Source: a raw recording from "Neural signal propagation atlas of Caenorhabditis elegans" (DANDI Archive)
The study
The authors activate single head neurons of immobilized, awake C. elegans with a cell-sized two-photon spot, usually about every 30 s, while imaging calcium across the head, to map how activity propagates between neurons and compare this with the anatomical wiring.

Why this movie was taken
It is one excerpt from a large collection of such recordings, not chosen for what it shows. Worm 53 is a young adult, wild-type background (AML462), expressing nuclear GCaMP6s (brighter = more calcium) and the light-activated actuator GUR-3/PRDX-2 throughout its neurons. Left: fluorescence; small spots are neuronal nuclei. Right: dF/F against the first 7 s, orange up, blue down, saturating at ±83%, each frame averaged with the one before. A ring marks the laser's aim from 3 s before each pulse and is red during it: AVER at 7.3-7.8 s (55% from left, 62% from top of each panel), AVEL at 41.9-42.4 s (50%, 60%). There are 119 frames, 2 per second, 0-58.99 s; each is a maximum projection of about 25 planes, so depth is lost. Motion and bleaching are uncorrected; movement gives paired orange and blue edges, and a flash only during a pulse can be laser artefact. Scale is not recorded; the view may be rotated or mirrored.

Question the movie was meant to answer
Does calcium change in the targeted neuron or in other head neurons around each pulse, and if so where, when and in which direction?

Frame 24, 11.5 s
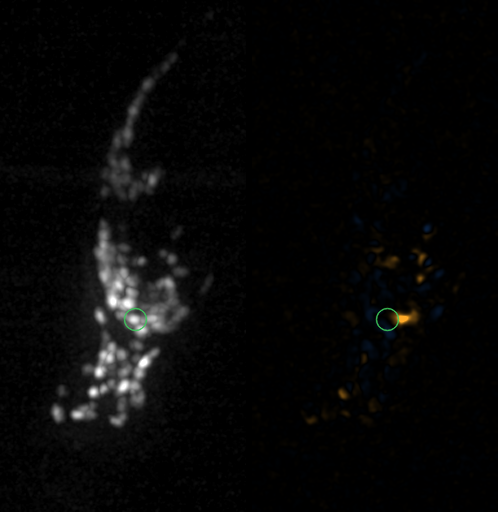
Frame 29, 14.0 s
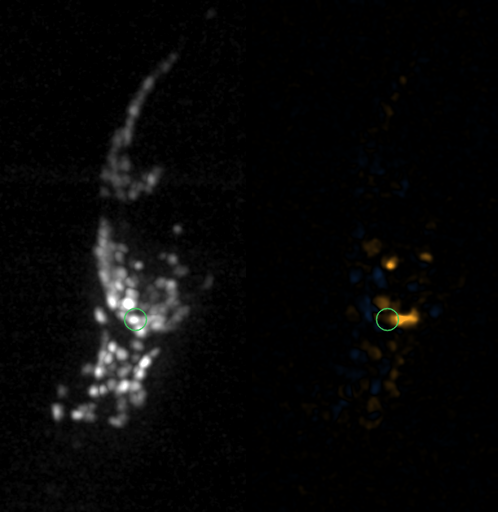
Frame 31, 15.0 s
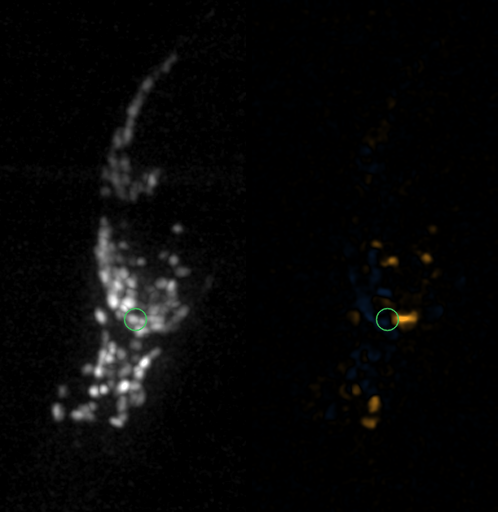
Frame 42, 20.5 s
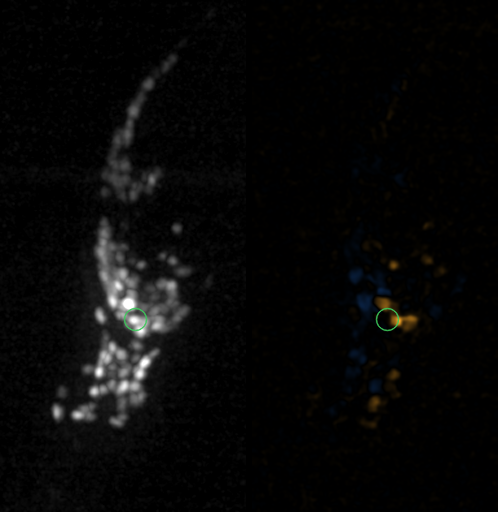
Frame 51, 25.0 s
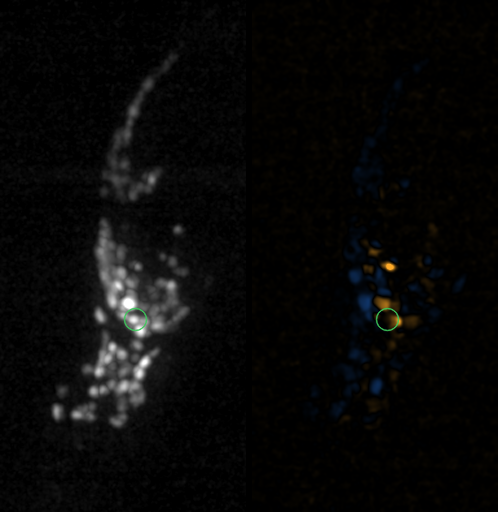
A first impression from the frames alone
Intermittent signal turns into a plateau lasting more than 30 s and outlasts both pulses. Frames: this nucleus is weakly positive from about 11.5 s, bright at 13-14 s, then flickers with growing peaks before stepping up near 26 s and staying high to 59 s. Dips coincide with tissue displacement and recover. Inference: the cell may switch into a persistent depolarized state, through a plateau potential, recurrent drive or slow peptide action. The early positive phase began after AVER's pulse, but the plateau is too late to assign to it.

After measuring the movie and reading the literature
Two neighbouring nuclei stay bright after a pulse
In one worm and one trial, two neighbouring nuclei brightened about 4 seconds after a laser pulse aimed at another neuron, brightened again from about 22 seconds without any recorded trigger, and stayed well above their starting level to the end of the clip; why they did so is untested.

Cause and mechanism come first, because neither could be tested: these movies carry no calcium-independent channel, depth data, neuron identity, repeat AVER trial, unstimulated control or unc-31 animal.

What is seen is a slow rise in two adjacent nuclei of one worm. The larger, at (262,140), is present from the first frame with constant width. It stays near baseline to about 11 s, is about twice baseline until 25 s, 3.4 times at 26-42 s and 2.7 times to the end. Among 57 nuclei found automatically it is the only one above 1.7x for 25 s or longer. A fainter nucleus beside it follows the same slow course, and fitting both spots keeps both rises.

The first reader's plateau is thus partly right. It declines after 29 s, and the data hardly separate a step at 26 s from a 6-7 s climb starting near 22 s. The cell jumps by up to 5 pixels. In fixed pixels this makes the dips; with tracking they disappear. The flicker matches one neighbour but not most sites, so only part of it is explained. Maximum projection and missing depth could still add a false component, and a 59 s excerpt hides whether the pair was high before.

The first phase may follow the AVER pulse: the region beside AVER half-rises at 10.5 s, this nucleus at 12.0 s. Four of 57 other sites also reach 1.3-1.4x at 12-15 s, so something broader happened. Over six movies 18 of 25 sustained rises start within 7 s of a pulse, against about 7 expected; seven do not. These are not independent events. The second phase has no recorded trigger, and the AVEL pulse is not followed by a rise here.

Long rises occur in three of five other worms, but none shows a second late rise. A switch inside the cell is not shown. Shared network drive is my leading reading, at about 0.5, with spontaneous activity, peptide action, an intrinsic plateau and artefact all open.

The nearest paper I opened is the source itself, which reports AVER-evoked activity, variable response shapes and little spontaneous activity at this light level. Sustained calcium in AIB, from stores and network input, is known, and worm ON-OFF states have been attributed to synaptic input. What remains new is one unidentified two-phase example. Repeated AVER pulses, three-dimensional tracking with tagRFP, and NeuroPAL identity would decide it.

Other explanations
Purely spontaneous activity coinciding with the pulse, P about 0.2. For: 7 s baseline, untriggered second phase. Against: pulse-linked rises above; authors report very little spontaneous activity at this light level.
Slow peptide action after AVER, P about 0.1. For: slow, long. Against: nothing specific; untested.
Intrinsic plateau or bistable switch, P about 0.1. For: stays high >30 s; step not excluded. Against: intermediate level, decline after 29 s, no clear two-peaked histogram, co-active twin (which could also be electrically coupled). Nuclear GCaMP6s does not report voltage (established).
Focus, depth motion or overlap artefact, P about 0.1 for the slow rise. For: jumps of up to 5 px, projection, no reference channel. Against: constant width, tracking removes displacement dependence, two-spot unmixing keeps both rises. For the flicker, motion and sampling P about 0.6: fixed-pixel dips are motion, residual tracked flicker is unresolved.

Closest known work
PMC10632145 (opened, passages): nearest; same recordings, AVER-evoked activity and variable response shapes. Left as new: only this single two-phase, >30 s example in an unidentified pair.
PMC6193023 (opened, passages): AIB shows transient or large sustained calcium depending on stimulus strength, through GLR-5 and IP3-sensitive stores. Same: sustained interneuron calcium from network input. Differs: identified cell, quinine, freely behaving worm; gives a non-electrical route to a long signal.
PMC10980225 (opened, passages): argues that ON-OFF states of AVA, RIM and VA5 more likely reflect synaptic input than intrinsic bistability. Differs: voltage models.
PMC8439659 (opened, passages): structured, cyclic population activity in immobilised worms. Differs: no single-cell stimulation.
PMC11228852 (opened, passages): the TWISP strain and its low optical crosstalk.
PMC8139836 (opening only): motor feedback sustains a motor state. PMC7704255 (opening only): cites plateau potentials in ASE and RMD.

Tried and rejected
Entering focus at 26 s: unlikely (visible from frame 1, same width); depth motion cannot be excluded without raw planes. In-plane motion as cause of the slow rise: not supported (target signal v y shift r 0.02; late tracked signal v displacement r -0.06). Twin as ghost or spill-over: not supported (no ghost beside two isolated nuclei at the same offset; two-spot fit). Identical consecutive frames: none.
Withdrawn from my first version: 'not a step' (undecided), 'drift under 1 px' (jumps to 5 px), 'flicker is jitter, 0.85' (now 0.6), 'dips do not track displacement' (they do in fixed pixels).
Positive control: the sustained-rise detector also found the visible late rise at (309,155).

